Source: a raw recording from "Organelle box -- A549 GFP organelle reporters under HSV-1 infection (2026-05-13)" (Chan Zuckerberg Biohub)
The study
Live A549 human lung adenocarcinoma cells, each well carrying one GFP-tagged organelle marker, were left uninfected or infected with mCherry-tagged herpes simplex virus 1 (HSV-1) at MOI 3 and imaged every 3 h on a spinning-disk confocal.

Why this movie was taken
It is one of 9 uninfected control fields (well A3) for the LAMP1 marker, to compare with 16 infected fields (well B3) shown with the same fixed contrast. No virus was added here. Top left: GFP-tagged LAMP1 (lysosome marker), a maximum projection that may not span the cells' whole depth. Top right: label-free phase, one plane. Bottom left: viral mCherry channel, one plane. Bottom right: Hoechst (DNA), one plane. There are 8 frames, at 0, 3, 6, 9, 12, 15, 18 and 21 h after virus was added to the infected wells; 0.352 µm per pixel. Fluorescence is reduced in size and shown with gamma 0.7; the brightest parts can saturate. Bleaching, drift and focus are uncorrected. Cells can move, divide or detach unseen between frames, and fields of one well may overlap. The field was not chosen for what it shows.

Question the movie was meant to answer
Without virus, how do the LAMP1 signal, cell shape, nuclei and mCherry channel look over 21 h, as a baseline for infected wells?

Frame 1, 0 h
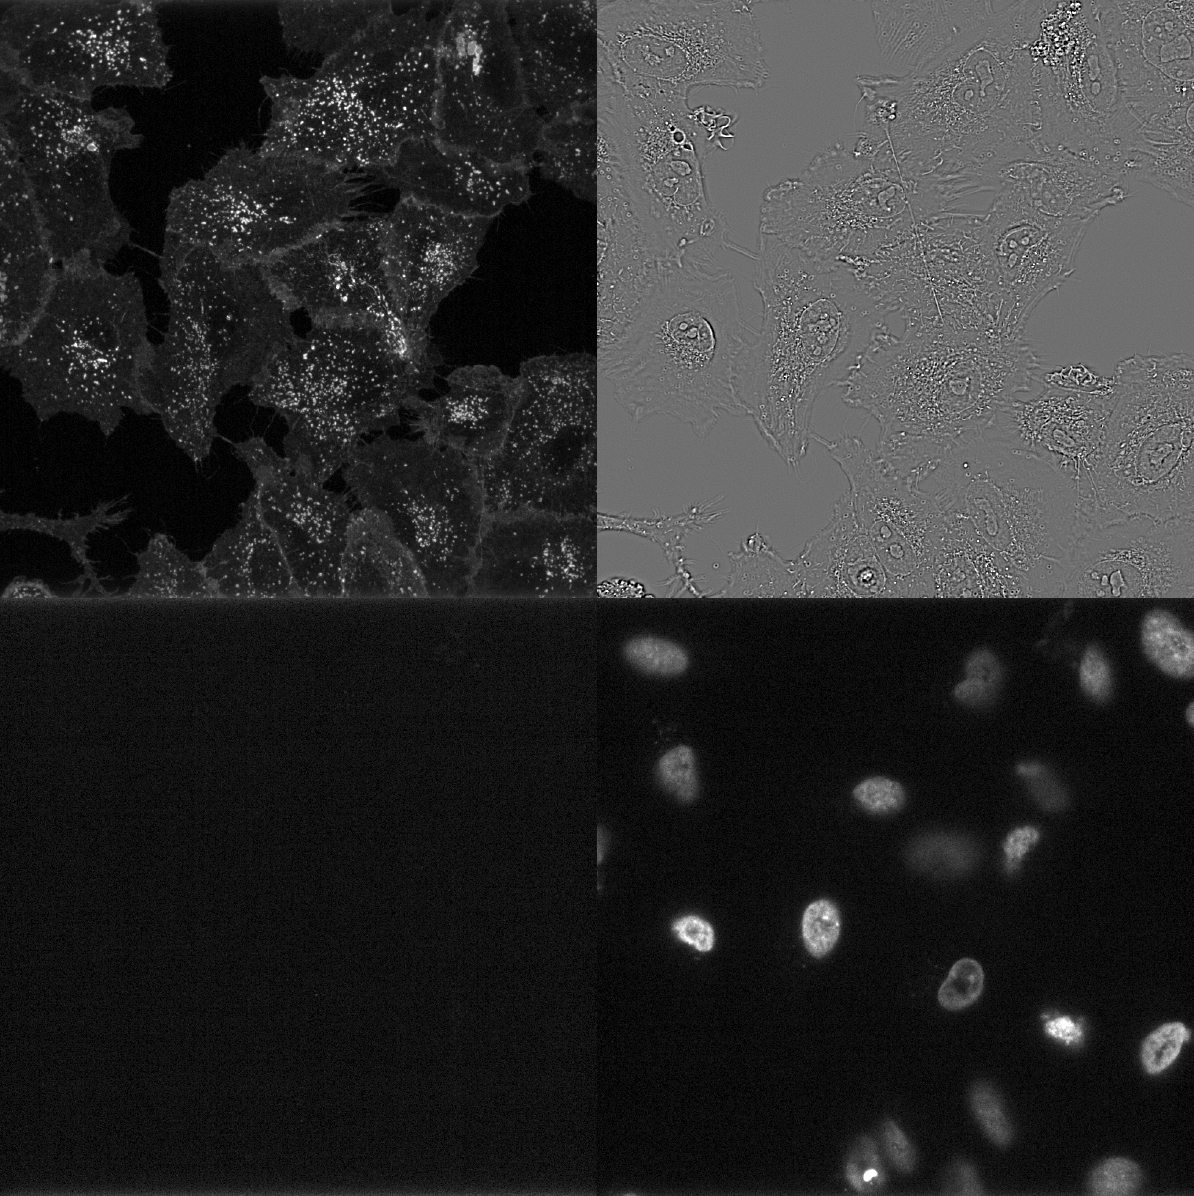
These A549 cells, derived from human alveolar epithelium, carry GFP-tagged LAMP1, a heavily glycosylated protein of late endosome and lysosome membranes. Lysosomes receive endocytic and autophagic cargo, degrade it with acid hydrolases, and are moved along microtubules by dynein (inward) and kinesins (outward). In other work, HSV-1 alters endomembrane traffic, autophagy, the cytoskeleton and nuclear architecture. This well received no virus, so it shows how far these features shift on their own.

The cells are now spread and attached in a subconfluent sheet. Many LAMP1 puncta gather around the nucleus while others scatter outward, the usual balance of lysosome transport. A fainter LAMP1 haze outlines cell borders and thin protrusions, probably the plasma-membrane pool, perhaps raised by overexpression. Cells facing open gaps extend fine fibres, consistent with adhesion and migration.

Most nuclei are smooth ovals with visible nucleoli in phase; the dim, blurred ones probably lie outside the single Hoechst plane. One small cell holds bright, ragged, condensed chromatin, either early mitosis or death, which one frame cannot settle. A compact DNA body overlapping a dim nucleus, matching a round phase inclusion, may be an engulfed apoptotic fragment, though LAMP1 is not enriched around it. The mCherry channel shows only background, as expected without virus.

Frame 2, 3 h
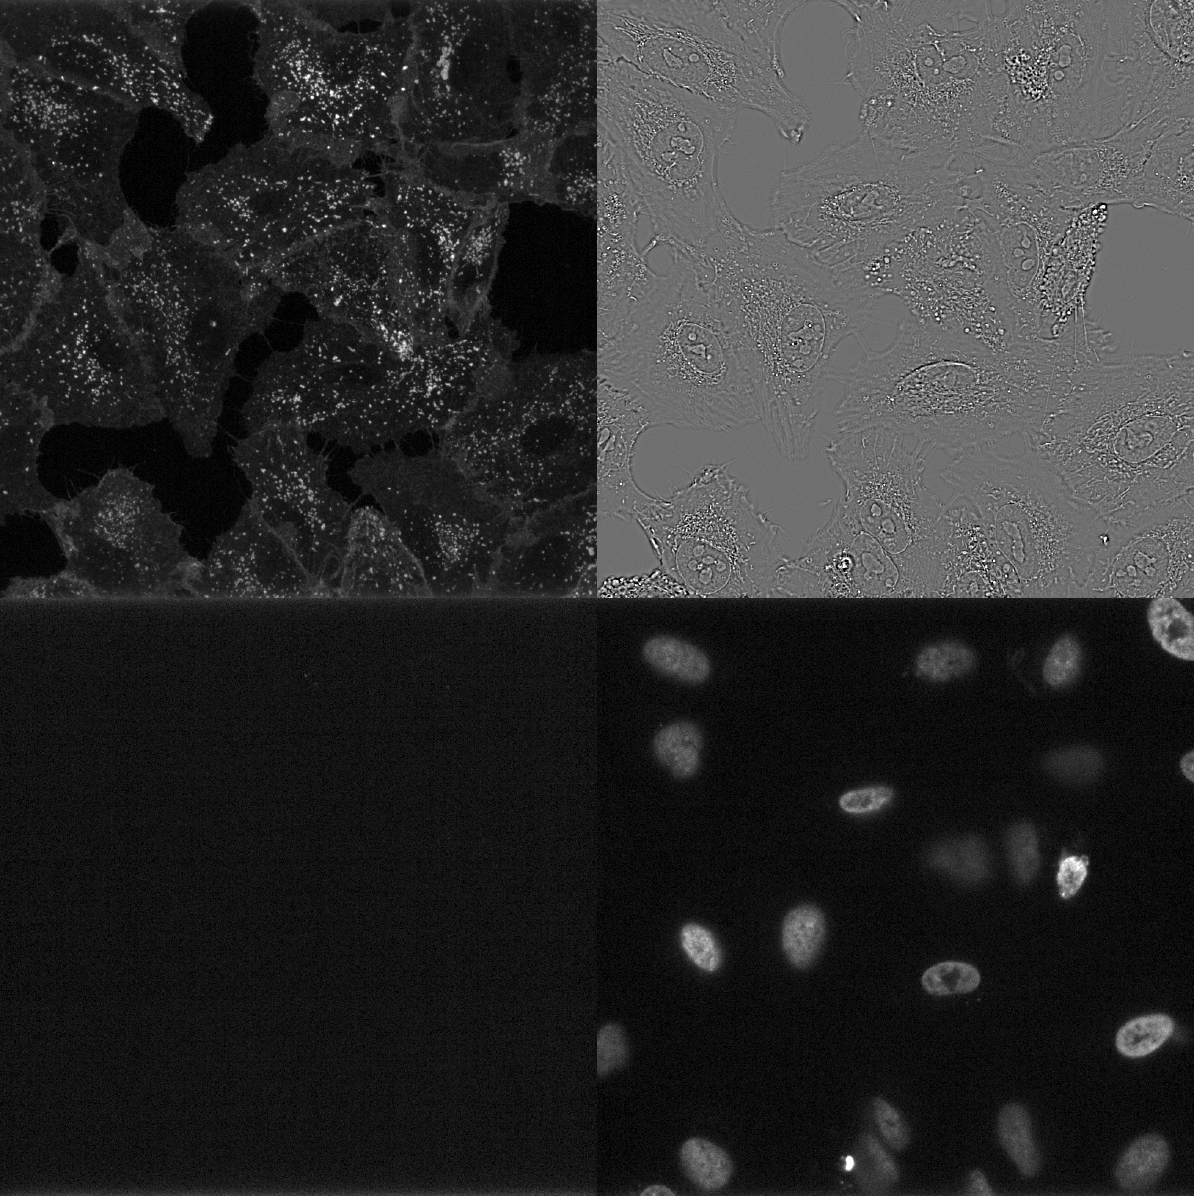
The uninfected cells are spreading and migrating, narrowing and reshaping the gaps in the sheet. Near one corner, where there had been mainly thin branched processes, a broad cell with its nucleus now occupies the space, probably having crawled in from outside the field. Some nuclei change with their cells: the kidney-shaped one is now a smooth oval along the long axis of its widened cell, probably reshaped by actin tension. Infected wells must be judged against this spontaneous variation.

In several cells LAMP1 puncta spread farther from the nucleus, suggesting more outward lysosome transport, though flattening alone could separate them.

The small cell with ragged chromatin has left its place. A similar granular cell, with a tight LAMP1 cluster beside an equally bright, budded nucleus, now sits at a gap edge about 55 µm away, plausibly the same one. If so, persistent bright, uneven chromatin without daughters argues against ordinary mitosis and favours stress or slow death. The compact DNA body now lies clear of the nucleus it overlapped, still with its phase inclusion, which fits an engulfed body carried in the cytoplasm. mCherry remains at background apart from a pin-point speck.

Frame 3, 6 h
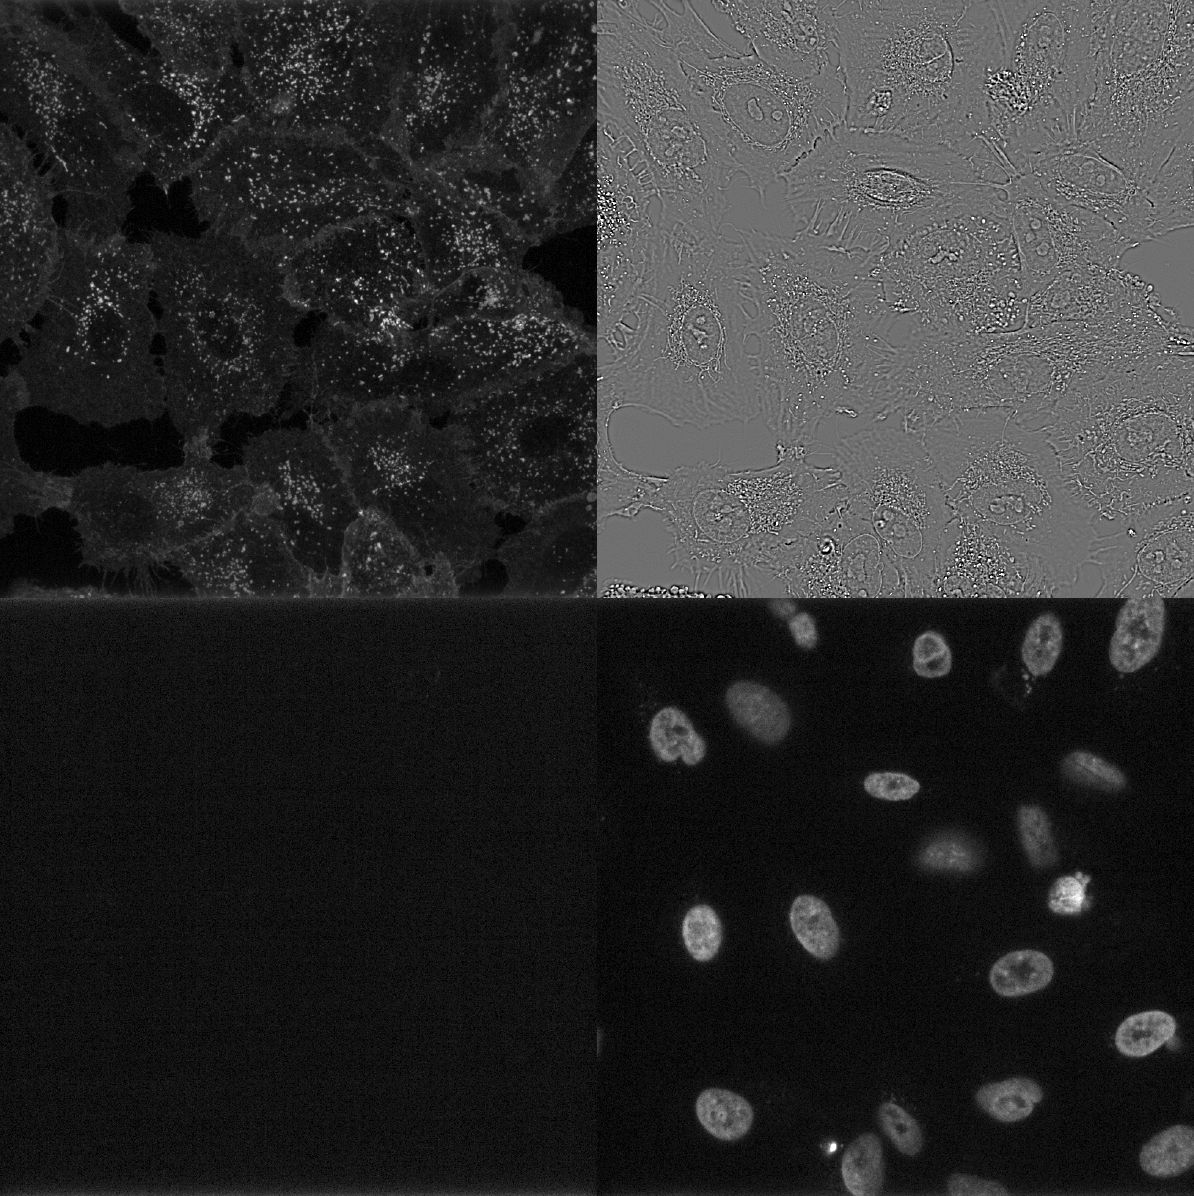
The uninfected cells keep crawling and flattening into open space. The large upper gap is mostly covered by a cell whose nucleus probably advanced about 30 µm with it, and the gap beside the granular cell has shrunk.

That granular cell has spread from a narrow upright form into a flatter shape, while its bright nucleus remains lobed with small buds. Spreading argues against the advancing death suggested earlier. A living cell with a misshapen nucleus, perhaps after faulty division, now fits better, though stress remains possible.

Other nuclei also deform: one gains a deep notch, and another becomes compact with a crease across it, probably an envelope fold. Sharper chromatin elsewhere is partly a focus change. Such shapes therefore need no virus.

Some cells now hold LAMP1 puncta close around the nucleus, so the outward spread was not a lasting trend. The presumed engulfed DNA body looks smaller, consistent with digestion or a shift out of plane. mCherry stays at background.

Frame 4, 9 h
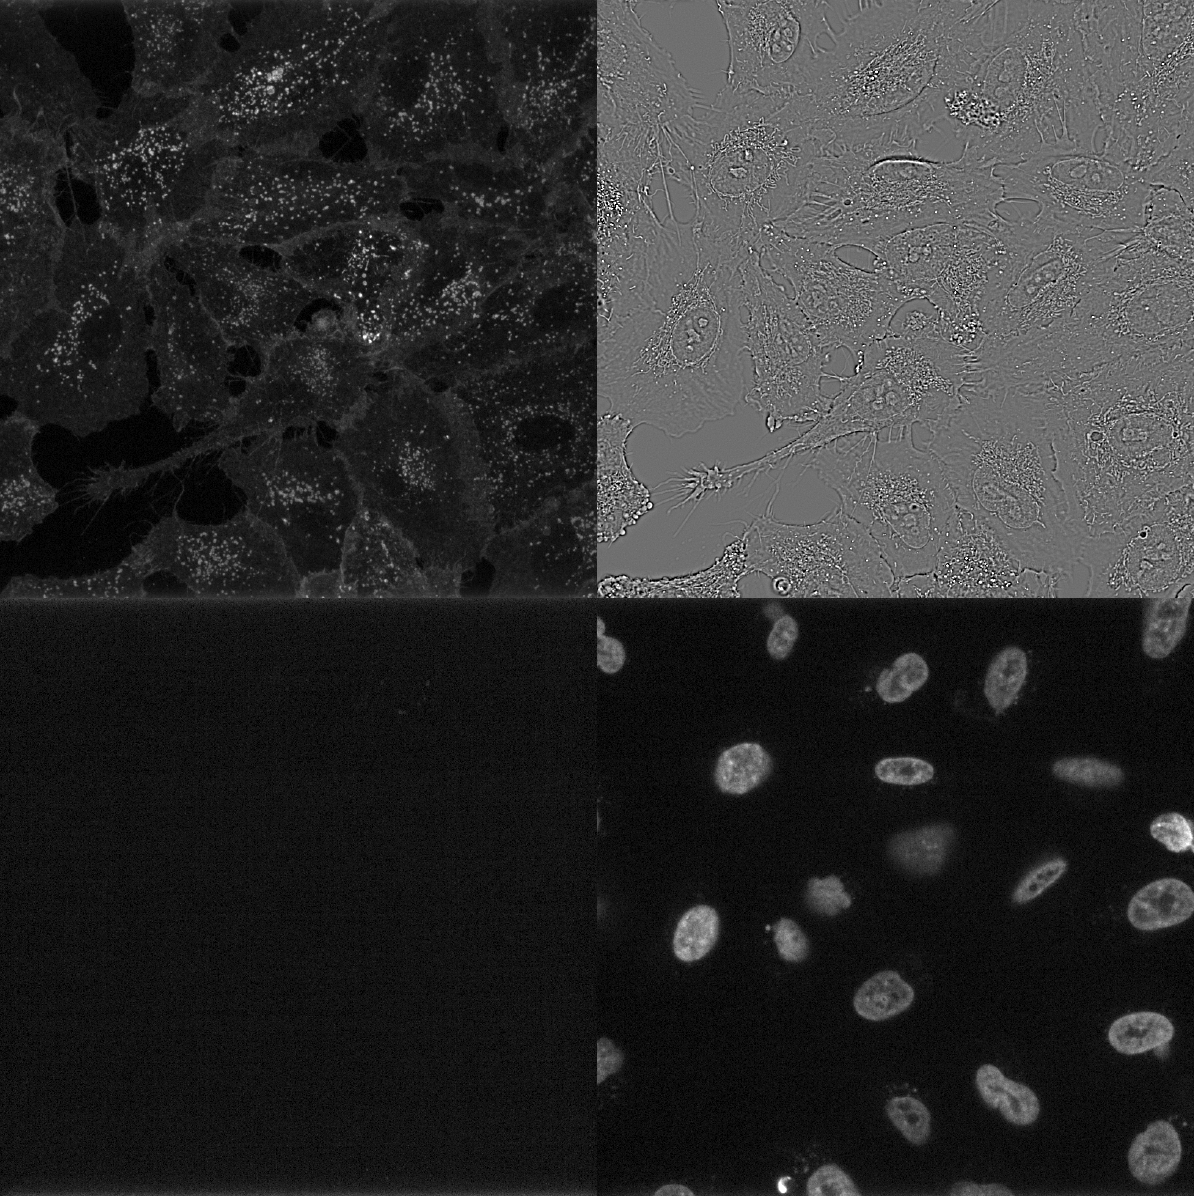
The uninfected population has probably gained a division. One broad cell with a single oval nucleus has given way to two narrower neighbours with smaller nuclei, one crumpled and one with a DNA speck beside it, possibly a micronucleus. Mitosis itself fell between frames, but freshly rebuilt daughter nuclei would look like this.

Migration is fast. The cell that filled the lower corner has left it: a nucleus with the same ring-like chromatin spot and the same cap of granules and fine LAMP1 puncta now lies about 70 µm away, implying over 20 µm/h. The long process behind it ends within its old footprint in a fan of fine fibres, so it is probably a trailing tail with retraction fibres still stuck to the substrate, not a new protrusion. Its departure enlarged the lower gap. Another cell, recognisable by its chromatin pattern, carried its nucleus about 54 µm and helped close the right-hand gap. The bright, misshapen nucleus probably moved right with its cell, which favours survival.

Another notched nucleus is now dumbbell-shaped. LAMP1 puncta cluster tightly beside the creased nucleus, perhaps around the centrosome, yet stay scattered elsewhere. The presumed engulfed DNA is now a brighter crescent in its inclusion, so its earlier shrinkage was probably a focus effect. mCherry stays at background apart from pin-point specks near a granular heap, probably autofluorescence.

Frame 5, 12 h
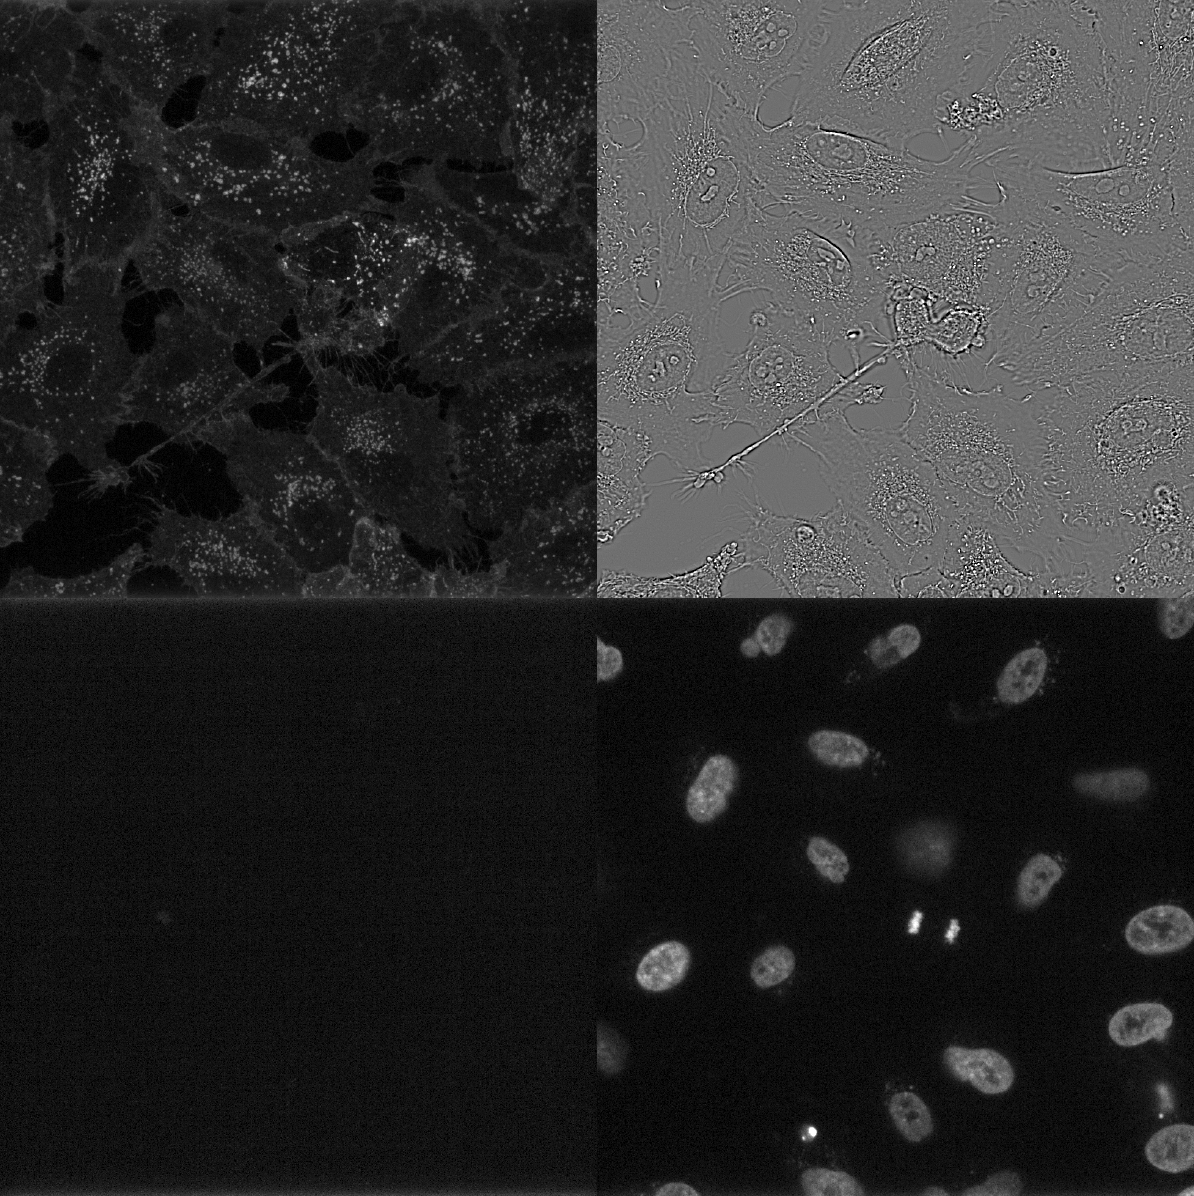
An uninfected cell is caught dividing: two compact chromatin plates about 13 µm apart lie in the lobes of a rounded, pinched cell, placing it in late anaphase or telophase, with cytokinesis under way. It is probably the fast-migrating cell from 9 h, since that nucleus is gone and the trailing tail still runs back from the dividing body, thinned to a strand while its tip has not moved. Rounding probably drew cytoplasm out of it while adhesion held the end.

The presumed daughters from the earlier division have moved apart, and one nucleus has smoothed, consistent with post-mitotic recovery; its DNA speck is no longer visible. The creased nucleus now shows two unequal lobes, and its tight LAMP1 cluster has loosened, so such clustering is reversible. The bright misshapen nucleus is no longer identifiable and may have left the field. A granular clump with blurred, irregular DNA and a bright dot has appeared beside the large cell at lower right, probably apoptotic debris. The presumed engulfed DNA is now a compact ball, still in a phase inclusion but farther from its neighbouring nucleus. Apart from one faint speck in a gap, probably debris, mCherry stays at background.

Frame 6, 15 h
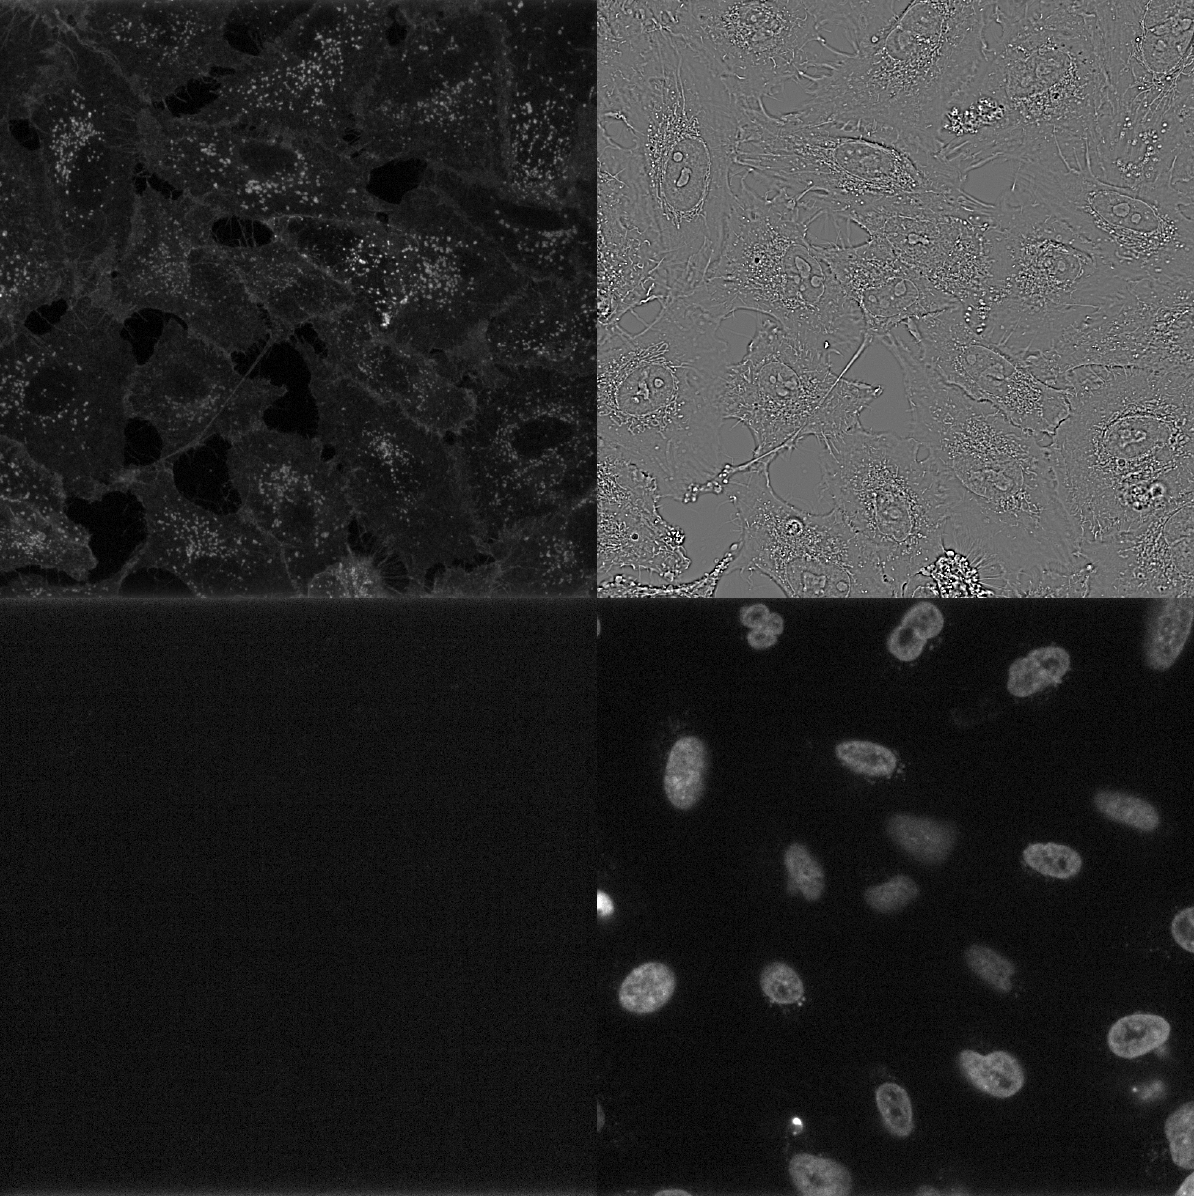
Division has finished in the uninfected cell caught at 12 h. Two small daughters, each with a decondensed nucleus, now lie flat in the sheet, their nuclei about 44 µm apart. The daughters have respread and separated within 3 h, and their dim, slightly irregular nuclei fit recent envelope reassembly, though focus contributes to the dimness. One daughter appears to have kept the trailing tail: it still joins that cell, but its end is beaded and the fan is reduced. The tip remains at its old anchor, so the tail is thinning and beading in place more than being pulled in. Both daughters contain fine LAMP1 puncta, while the brightest cluster stays with a neighbour.

Nuclear shape keeps changing without virus. The nucleus that had one bud now shows several lobes, and the creased one remains bilobed. A cell at the lower edge looks dense and contracted, while very bright DNA has appeared at the left edge; either could be mitosis or death. The DNA-bearing clump now lies closer to the nucleus of the large lower-right cell. The presumed engulfed DNA remains compact. The faint mCherry speck is gone, supporting debris, and the channel stays at background.

